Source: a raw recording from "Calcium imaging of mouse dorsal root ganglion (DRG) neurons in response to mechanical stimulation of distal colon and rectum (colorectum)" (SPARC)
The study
The authors remove mouse colorectum with its spinal nerves and dorsal root ganglia (DRG) still attached, keep it in warm Krebs solution, and image sensory neurons while stimulating the colorectum mechanically (distension, mucosal shear) and then chemically. The collection was made to characterise the chemosensitivity of colorectal afferents and locate them among thoracolumbar and lumbosacral DRGs.

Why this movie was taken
It is one of many routine recordings, not chosen for what it shows. It films the T13 DRG of mouse 20200609 (female, 19.7 weeks, zymosan group; the record does not explain the group). By its file name, the stimulus is fluid flow along the colorectal lining; onset is not recorded. VGLUT2-Cre sensory neurons express GCaMP6f (brighter when calcium rises). Only a small share of the neurons serve the colon. Top: widefield fluorescence, reduced in size. Bottom: same field, aligned, each spot's rise over baseline relative to its surroundings (black none, white 4%), lightly smoothed. It hides field-wide changes; movement, focus shifts or debris can light it up, and rings or crescents are probably dust. 175 frames, listed as 0 to 34.8 s, one kept in 12, so brief events may be missed. The record's frame rate and pixel size do not fit this file; scale unknown.

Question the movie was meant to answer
Do any neurons in this ganglion change their calcium signal during mucosal shear, and if so which and when?

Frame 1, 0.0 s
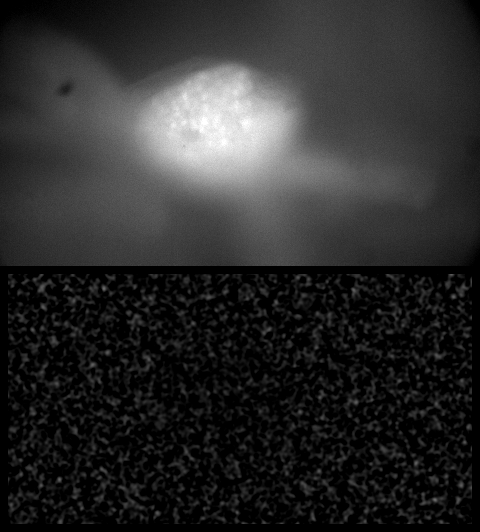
The T13 ganglion holds the cell bodies of sensory neurons, each with one axon that splits, one branch running out to the periphery and the other into the spinal cord. The few that serve the colorectum probably reach it through the splanchnic nerves. When flow drags on the lining, mechanically gated channels in their endings can depolarise them. If spikes form, they travel along the nerve and can invade the soma, where voltage-gated channels admit calcium and GCaMP6f brightens. The experiment therefore reads out, at the soma, a stimulus delivered far away in the gut. Zymosan can sensitise colonic afferents in other work, but this animal's exact treatment is unexplained.

The ganglion appears to be at rest. Tightly packed somata are resolved as bright spots in its upper middle part, while deeper or out-of-focus cells merge into haze, and a fainter strand, probably nerve or root, leaves one end. Steady brightness mixes reporter level, resting calcium and depth, so the brightest cells need not be firing. The rise-over-baseline map shows only fine speckle, inside and outside the ganglion alike, with no soma-sized spot standing out. No neuron is detectably responding yet, and whether shear has begun is unknown.

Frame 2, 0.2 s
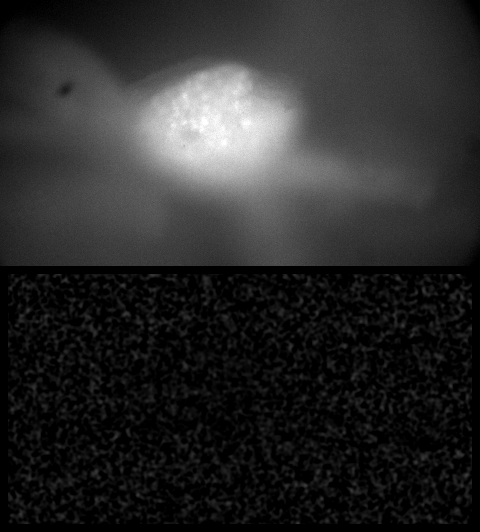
The ganglion still shows no detectable response. The same cluster of bright somata keeps its pattern, and no soma-sized spot rises on the map. The speckle has weakened both inside the ganglion and in the tissue around it, so this is measurement noise rather than neurons lowering their calcium.

In other preparations GCaMP6f begins to brighten within tens of milliseconds of firing, so a strong burst during this 0.2 s would probably have started to show in a well-focused soma. One or two spikes could still be lost in the noise or in the out-of-focus haze, so the absence of signal does not prove electrical silence. The quiet could mean that shear has not begun, that it has not brought colonic endings to threshold, or that few of the visible cells supply the colon.

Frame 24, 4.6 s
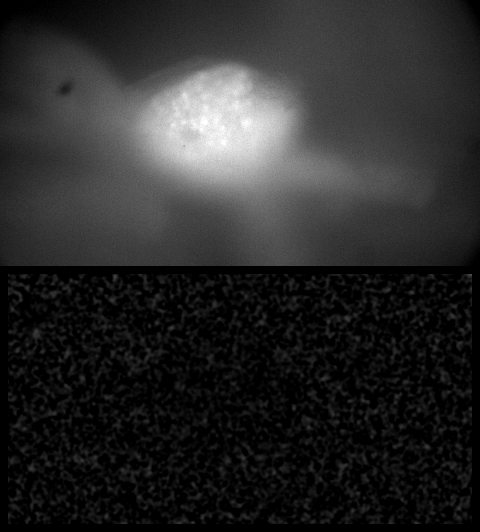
The T13 neurons stay without a detectable calcium response through these 4.4 s. The bright somata keep the same pattern, and no soma-sized spot appears and persists over them on the map. The speckle is actually finer and dimmer over the ganglion than in the surrounding tissue, probably because the brighter GCaMP6f signal has less relative noise. A modest rise in a focused cell should therefore be easier to see here than elsewhere. Outside the cluster, a dark speck in the neighbouring tissue gives weak rises at about 1.8 to 2.8 s and 3.6 to 4.2 s. They fit an opaque speck jittering over glowing tissue better than a neuron, while the ganglion itself stays in place. The faint patch beside the ganglion at 4.6 s is close to the noise.

This longer quiet is more informative than the first 0.2 s. Sustained firing in a well-focused soma would be expected to build up calcium and keep the reporter bright across several frames. Sparse spikes, or responses in blurred, deeper cells, could still be missed. Whether flow has begun remains unknown, so this is not yet evidence that the colonic afferents here are insensitive to shear.

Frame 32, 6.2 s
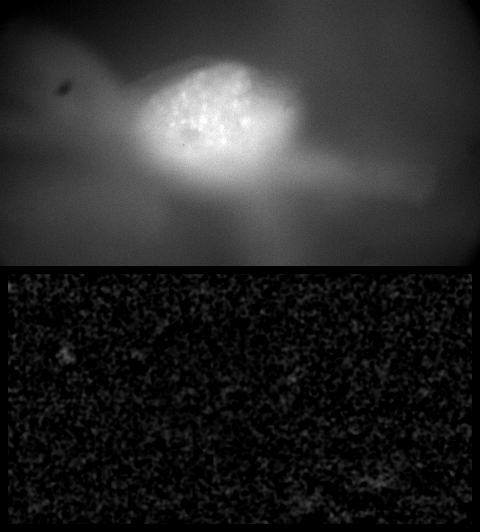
The T13 neurons show no convincing calcium response, but the tissue itself has just been tugged. At 6.2 s, patches appear beside the dark speck in the neighbouring tissue, at one edge of the ganglion and in the tissue below the strand, while no soma-sized spot stands out over the resolved cell bodies. The ganglion's outline and somata jump together within 0.2 s by a small fraction of a soma's width, and the strand moves about twice as far. Movement therefore explains these patches better than firing at several places outside the cell cluster, and the pull probably acts mainly on the strand's side.

Just before the tug, from about 5.4 to 6.0 s, two tiny spots rise by less than 1%, one in the upper soma cluster and one near the blurred lower margin. The upper one is no larger than noise produces elsewhere and the lower only slightly so, so neither can be called a responding neuron.

The cause of the tug is unknown. Flow starting in the colorectum, muscle contraction pulling on the attached nerves, or bath movement could all move the ganglion. It therefore cannot be used to date shear onset, and any soma that brightens now must outlast the movement to count as a response.

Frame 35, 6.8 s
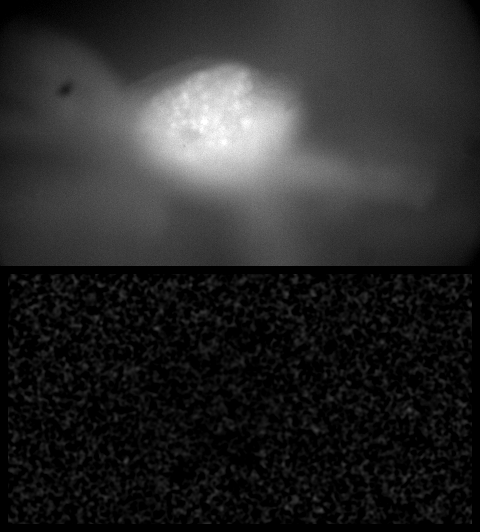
The tissue's brief displacement has probably reversed, and no T13 neuron is left with a detectable calcium rise. The patches beside the dark speck and below the strand persist at 6.4 s, then are essentially gone by 6.6 s, and the map is back to fine speckle at 6.8 s. Over the same interval the ganglion's outline shifts slightly and its somata look a little softer, as expected if the tissue moved or changed depth. Separate sites outside the cell cluster losing their signal almost together supports the earlier reading of movement; independently firing neurons would be less likely to fade in step.

A short, reversible tug fits a muscle twitch, a pulse in the bath or a disturbance from the flow line, but these frames cannot separate them. No resolved soma brightens during the movement or outlasts it, so there is still no sign that shear has driven sustained firing in these cells.

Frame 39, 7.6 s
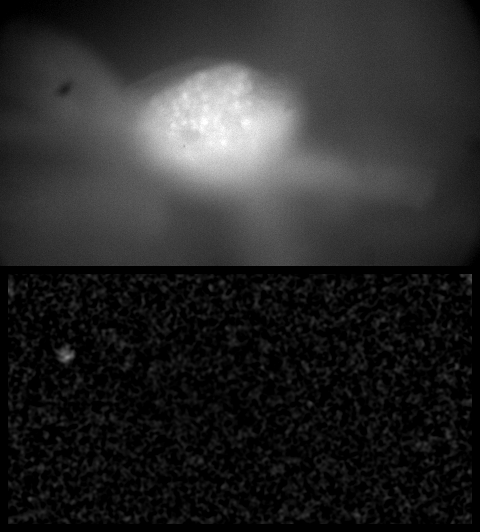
The T13 neurons still give no detectable calcium response. The map stays at fine speckle through 7.4 s, and the compact patch that appears at 7.6 s falls on the dark speck in the neighbouring tissue, well outside the cluster of somata. The speck looks very slightly displaced and tilted, so tissue glow it had been blocking is probably being uncovered, which reads as a local rise without any calcium entering a cell. The abrupt onset alone would not rule out firing, but the location argues strongly against it.

The same site lit up at 6.2 s, so this is probably a second small tug or focus change, perhaps from muscle contraction, the bath or the flow line. Two such movements about 1.4 s apart are too few to call a rhythm or to date shear onset. Over the resolved somata nothing rises above the noise, so any mechanical disturbance reaching the ganglion is not visibly exciting its cell bodies.

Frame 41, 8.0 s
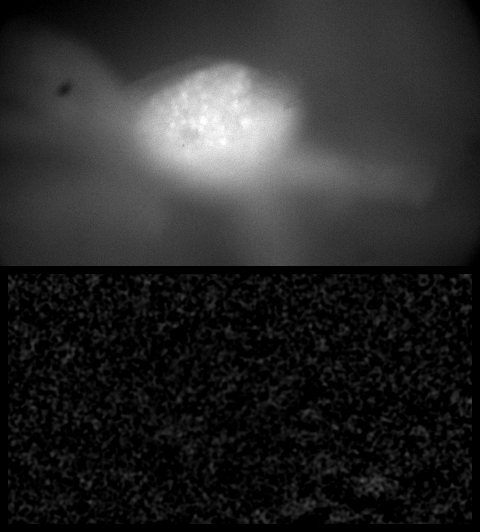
The second tissue movement has carried the ganglion along and is still holding it displaced, yet no T13 neuron shows a detectable calcium rise. The ganglion shifts at 7.8 s by a small fraction of a soma's width, the strand again by more, and both remain there at 8.0 s. The patch on the dark speck holds at 7.8 s and is essentially gone by 8.0 s. A drop to noise within about 0.2 s is fast for a DRG soma, where calcium raised by firing usually takes longer to be cleared, so this supports the speck having uncovered and then re-covered tissue glow.

Faint, diffuse patches appear below the strand at 7.8 s and are clearer at 8.0 s, as the speck's patch disappears. They lie away from the resolved somata and have no cell-like outline, so out-of-focus tissue shifting or tilting explains them better than active cells. By 8.0 s the somata look slightly softer, which fits a small change in depth. A faint hint along the ganglion's blurred lower margin barely exceeds the speckle and cannot be assigned to a neuron.

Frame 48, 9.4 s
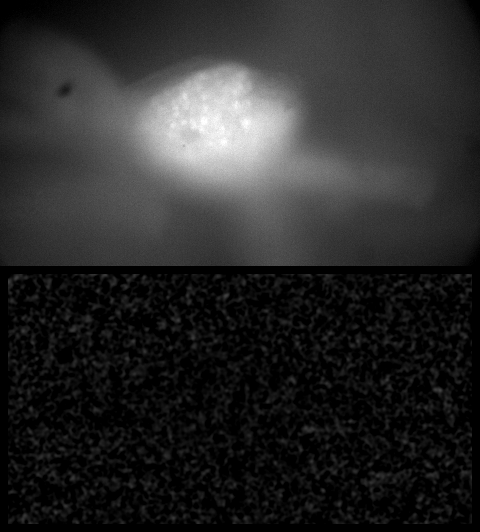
The ganglion is held displaced for more than a second before the second tug relaxes, and still no T13 neuron shows a detectable calcium rise. The ganglion stays shifted until about 9.0 s and has largely returned by 9.4 s. The diffuse patches below the strand follow the same course: they hold from 8.0 to about 9.0 s, weaken by 9.2 s and are nearly lost in the speckle at 9.4 s.

A rise and fall over a second or more could pass for a GCaMP6f transient, so timing alone does not exclude calcium here. The patches are broad, without a soma-like outline, lie away from the resolved cell bodies and track the displacement, so out-of-focus tissue moving and relaxing back remains the better reading. The hint along the ganglion's lower margin lingers near the noise and fades over the same period, which suggests the same cause rather than a deep neuron firing. The somata keep their pattern throughout.

The first tug was over in under half a second, whereas this one was sustained. That fits a longer pull, such as a slow contraction or a lasting flow or bath change, but does not identify its source.

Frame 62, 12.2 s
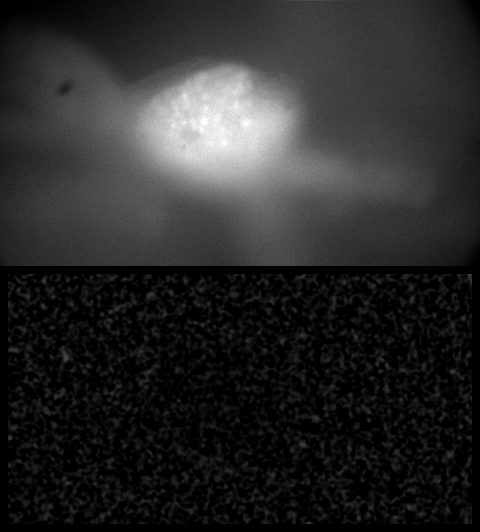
The T13 neurons remain without a detectable calcium response through these 2.8 s, although the tissue is tugged a third time. From about 11.0 to 11.8 s the ganglion shifts again, roughly a third as far as in the previous displacement, and the patches below the strand return weakly at 11.2 to 11.6 s before fading. Their reappearance with the shift, in the same place, strengthens the reading that they mark moving tissue and not active cells. The resolved somata keep their pattern, with no soma-sized spot appearing over them and persisting.

At 12.2 s a faint mark reappears on the dark speck in the neighbouring tissue. It barely exceeds the noise and sits where movement has already produced false rises, so at most it hints at another slight shift, not a neuron firing.

A soma strongly driven by these tugs, or by sustained shear, would probably show raised calcium over several of these frames, since DRG somata usually clear calcium over a second or more. None does. Sparse spikes or blurred deep cells could still be missed, and flow may not have started.

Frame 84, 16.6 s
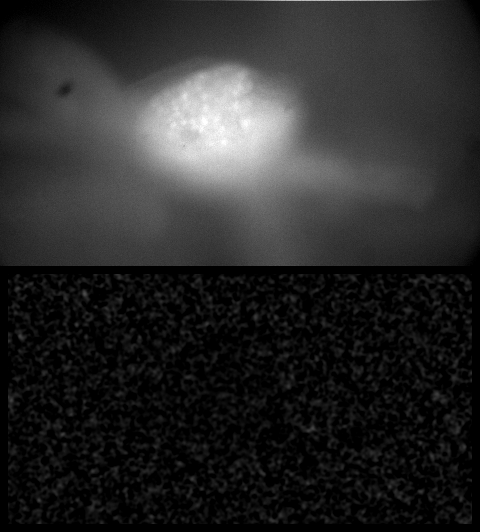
The T13 neurons still show no detectable calcium response, while the tissue beside the ganglion probably moves slightly at least twice more. The signal at the dark speck, barely above noise at 12.2 s, is clear at 13.0 s, gone at 13.6 s, back at 14.4 s and again at 15.0 s, weaker at 15.2 s and lost by 15.8 s. The faint mark I hedged about at 12.2 s was therefore probably the start of a real shift.

A cell could fire repeatedly too, but this signal keeps returning to an opaque speck outside the soma cluster, so brief uncovering of tissue glow remains the better reading. The ganglion itself is barely displaced now, unlike at 6.2 and 7.8 s, so this is mostly a local jitter of the neighbouring tissue. The recurrence makes a repeated source more likely, such as perfusion pulses, vibration or muscle contractions. The spacing looks irregular, but a fast pulse sampled every 0.2 s could look irregular too.

The somata keep their pattern and hold their focus to 16.6 s, and none shows sustained firing.

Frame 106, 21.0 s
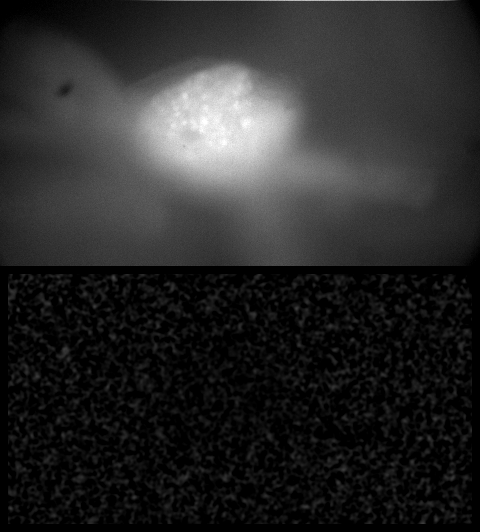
The T13 neurons show no detectable calcium response through these 4.4 s, with the ganglion almost still and its somata in steady focus. None rises and persists on the map, so strong sustained firing in the resolved cells is unlikely in this stretch.

The tissue beside the ganglion probably keeps jittering: the dark speck's signal returns at 17.4 s, more weakly at 18.6 to 19.2 s, and clearly at 20.8 s before fading toward the noise at 21.0 s. The ganglion does not shift visibly with these rises, so they report movement of the speck's own tissue and say little about the pull reaching the sensory cell bodies.

The quiet does not show that colonic afferents ignore shear: flow may not have begun, few visible cells may supply the colon, and sparse spikes could escape detection.

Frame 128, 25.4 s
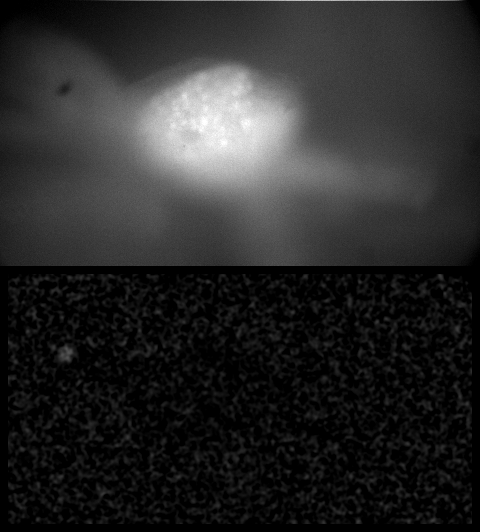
One T13 neuron has now responded. A compact, soma-sized spot rises in the upper part of the soma cluster, on the strand's side and beside a brighter cell, from about 21.6 s. It peaks near 22.2 to 22.4 s, about 1% above its surroundings, and is lost by about 23.6 s. The true rise in this cell is probably larger, because out-of-focus glow from its neighbours dilutes it. A rise over well under a second and a fall over about another second fit calcium entering with a short burst of spikes and then being cleared. Movement is a poor explanation: the ganglion shifts only minutely, neighbouring somata do not change, and the larger tugs at 6.2 and 7.8 s produced no such spot there.

This neuron is probably a colorectal afferent. In a separate recording of the same ganglion, probably during graded distension, a soma at the same position brightens more strongly. In related lumbosacral recordings some afferents answer both distension and shear flow (PMC6513768), but muscular-mucosal afferents are described for the pelvic pathway only (PMC6288476). A stretch-sensitive T13 ending driven by flow-related wall strain is therefore at least as plausible. With flow onset unrecorded, spontaneous firing cannot be excluded.

The dark speck's separate signals at 22.4, 23.2, 24.6 and 25.4 s lie outside the cluster, change shape and again fit jittering tissue.

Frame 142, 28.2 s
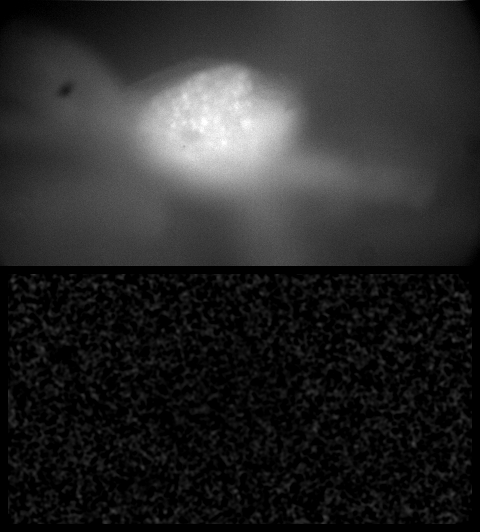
The neuron that brightened near 22 s stays at baseline, so its firing was a short episode and not the start of sustained drive, and no other T13 soma joins it. If flow is continuing, this could mean that the ending adapted or answered only a transient strain; if not, the stimulus may simply have ended. The movie cannot separate these.

The tissue disturbance seen at 25.4 s has probably reversed quickly. The dark speck's patch is gone by 25.8 s. This drop within 0.4 s is faster than a DRG soma usually clears calcium after strong firing, and faster than the fall in the responding neuron, so it fits the speck covering tissue glow again. A faint mark there at 26.8 s barely exceeds the noise.

The ganglion and its strand sit very slightly displaced at 28.2 s, after a slow drift, but the resolved somata keep their pattern and none rises on the map. Sparse spikes and deeper cells remain untested, and whether shear is under way is still unknown.

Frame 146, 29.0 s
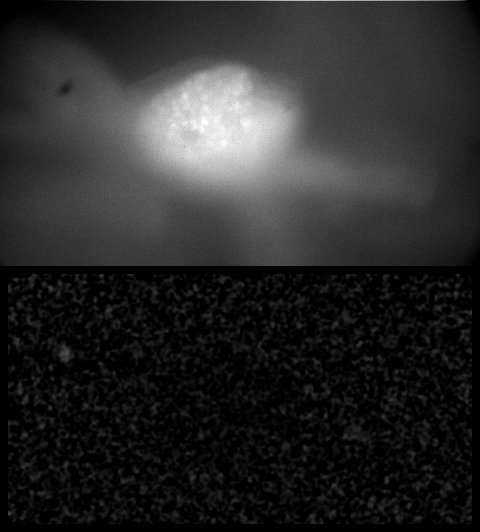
The T13 neurons are quiet, including the one that brightened near 22 s, while the tissue beside the ganglion has probably begun another small shift. The dark speck's site is at or below the speckle from 28.2 to 28.8 s, then shows a compact rise at 29.0 s, as in the earlier movements.

A very faint, diffuse patch also lies over the strand leaving the ganglion at 29.0 s. Calcium can rise in active axons, but this patch barely exceeds the noise and coincides with the movement, so it is not evidence of nerve traffic. The resolved somata shift very slightly and look a little softer, yet keep their pattern, and none rises on the map. The disturbance has no visible effect on their calcium so far.

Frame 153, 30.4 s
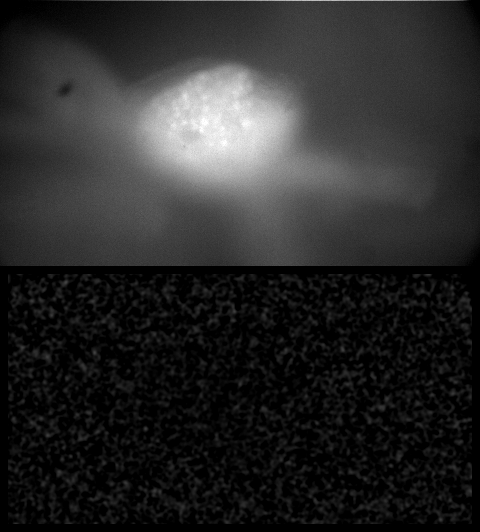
The T13 neurons show no detectable calcium response, and the small tissue shift that began at 29.0 s has probably already reversed. The dark speck's signal is weaker at 29.2 s and lost in the speckle by 29.4 s, and it stays absent through 30.4 s. The faint patch over the strand is also gone by 29.2 s. A brief, near-noise mark that fades alongside the speck's signal fits movement or noise better than calcium rising in axons.

The ganglion itself has not returned: it stays slightly displaced and its resolved somata remain a little softer than earlier, as expected of a slow drift in position and depth beneath the brief jitters. A weak response would be slightly harder to detect now, but no soma-sized rise appears and persists, so the disturbance has left no visible aftereffect on somatic calcium. A pinpoint mark near the ganglion's lower margin at 30.4 s is smaller than the resolved somata and close to the noise, so it does not count as a responding cell.

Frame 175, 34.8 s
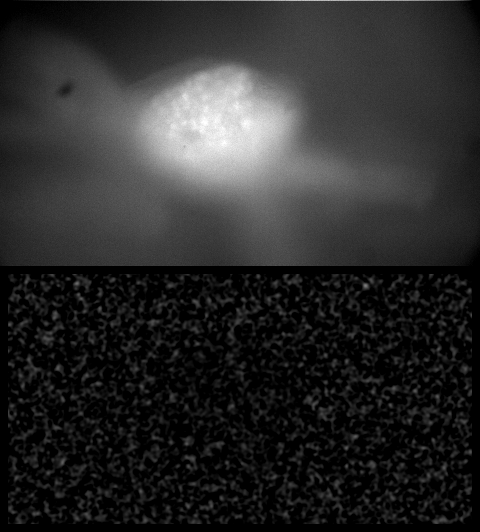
The T13 neurons end the recording quiet, and the neighbouring tissue stays comparatively still. At the dark speck only a mark barely above noise appears, near 32.2 s, and the resolved somata keep their pattern with no lasting rise over them. The pinpoint mark at 30.4 s is gone by 31.2 s, as expected of noise. Speckle strengthens at 34.8 s inside and outside the ganglion together, so it is not neurons activating. Like the stronger speckle at 0.0 s, it probably reflects less smoothing at the ends of the recording.

Across the whole movie, one soma in the upper cluster visibly raised its calcium, once, from about 21.6 to 23.4 s; the recurring signals outside the cluster were probably tissue movement. The response was small, brief and confined to one cell, as expected if few T13 neurons serve the colorectum. It did not recur in the last 11 s, so sustained firing is unlikely in this cell or in the other focused somata. With flow onset unrecorded, the timing fits a response to shear but does not prove one, and the silence of the other cells cannot be called insensitivity.

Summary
The T13 ganglion houses sensory somata whose axons link peripheral tissues to the spinal cord; only a few serve the colorectum. Shear can open mechanically gated channels in their endings. If spikes then invade the soma, calcium enters and GCaMP6f brightens.

One neuron in the upper soma cluster did this once: it brightened from about 21.6 s, peaked near 22.2–22.4 s at about 1% above its surroundings, and was back at baseline by about 23.6 s. The other resolved somata kept their steady pattern. Separately, the tissue moved. The ganglion was tugged at 6.2 s, held displaced from 7.8 to about 9 s, and nudged near 11.0–11.8 s, with the strand moving farther than the ganglion and diffuse patches appearing below it each time. An opaque speck beside the ganglion also gave brief rises from about 2 s until 29 s, mostly while the ganglion stayed nearly still, which fits local jitter better than firing cells. From about 28 s the ganglion drifted slightly and softened.

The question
Yes, one neuron changed its calcium signal, at about 21.6–23.4 s. It lies on the strand's side of the upper soma cluster, beside a brighter cell. Its spot is soma-sized, lasts many frames, stands well above any other excursion seen over the ganglion while the tissue was still, and does not coincide with a movement large enough to create it. A soma at the same position brightens more strongly in another recording of this ganglion, probably made during distension, which makes it a likely colorectal afferent.

Flow onset is unrecorded, so the movie cannot show that shear caused the response. Two weaker hints at 5.4–6.0 s, one at the same soma and one near the lower margin, are too close to noise to count. Strong sustained firing in the other focused somata is unlikely. Sparse spikes, brief events between kept frames and blurred deeper cells could be missed. The ganglion's overall fluorescence falls by about 2% through the recording, so no ganglion-wide rise is evident.

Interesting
1. The responding neuron probably answers distension as well as firing here. Muscular-mucosal afferents respond to both stimuli in lumbosacral ganglia (PMC6513768), but are described for the pelvic pathway only (PMC6288476), so flow may instead have strained the wall and driven a stretch-sensitive ending. Confidence is high that the cell responded, moderate that it is colorectal, low on its class. Repeated timed flow pulses with pressure monitored would test this.

2. The tissue shifts repeatedly. Perfusion, the flow line or contractions pulling on attached nerves could do this. A related preparation already kept nifedipine in its bath (PMC6513768); if this one did too, contraction is less likely. I am confident of movement, but not its source. Filming the colon simultaneously and pausing flow and perfusion separately would help.

3. The largest tugs, at 6.2 and 7.8 s, evoked no clear calcium rise, whereas the one response came when the ganglion was nearly still. Small tugs may not excite these cell bodies, although cultured DRG neurons can respond to direct probing (PMC1563451). Confidence is moderate for strong firing, low for single spikes. Calibrated nerve tugs, with electrical nerve stimulation as a positive control, would test this.

4. Apart from that one event, no ongoing calcium transients are evident despite the zymosan grouping. Any sensitisation may leave most cells quiet without an adequate stimulus. Confidence is low from one short recording. Retrograde labelling from the colon and longer baselines in treated and control mice would test it.

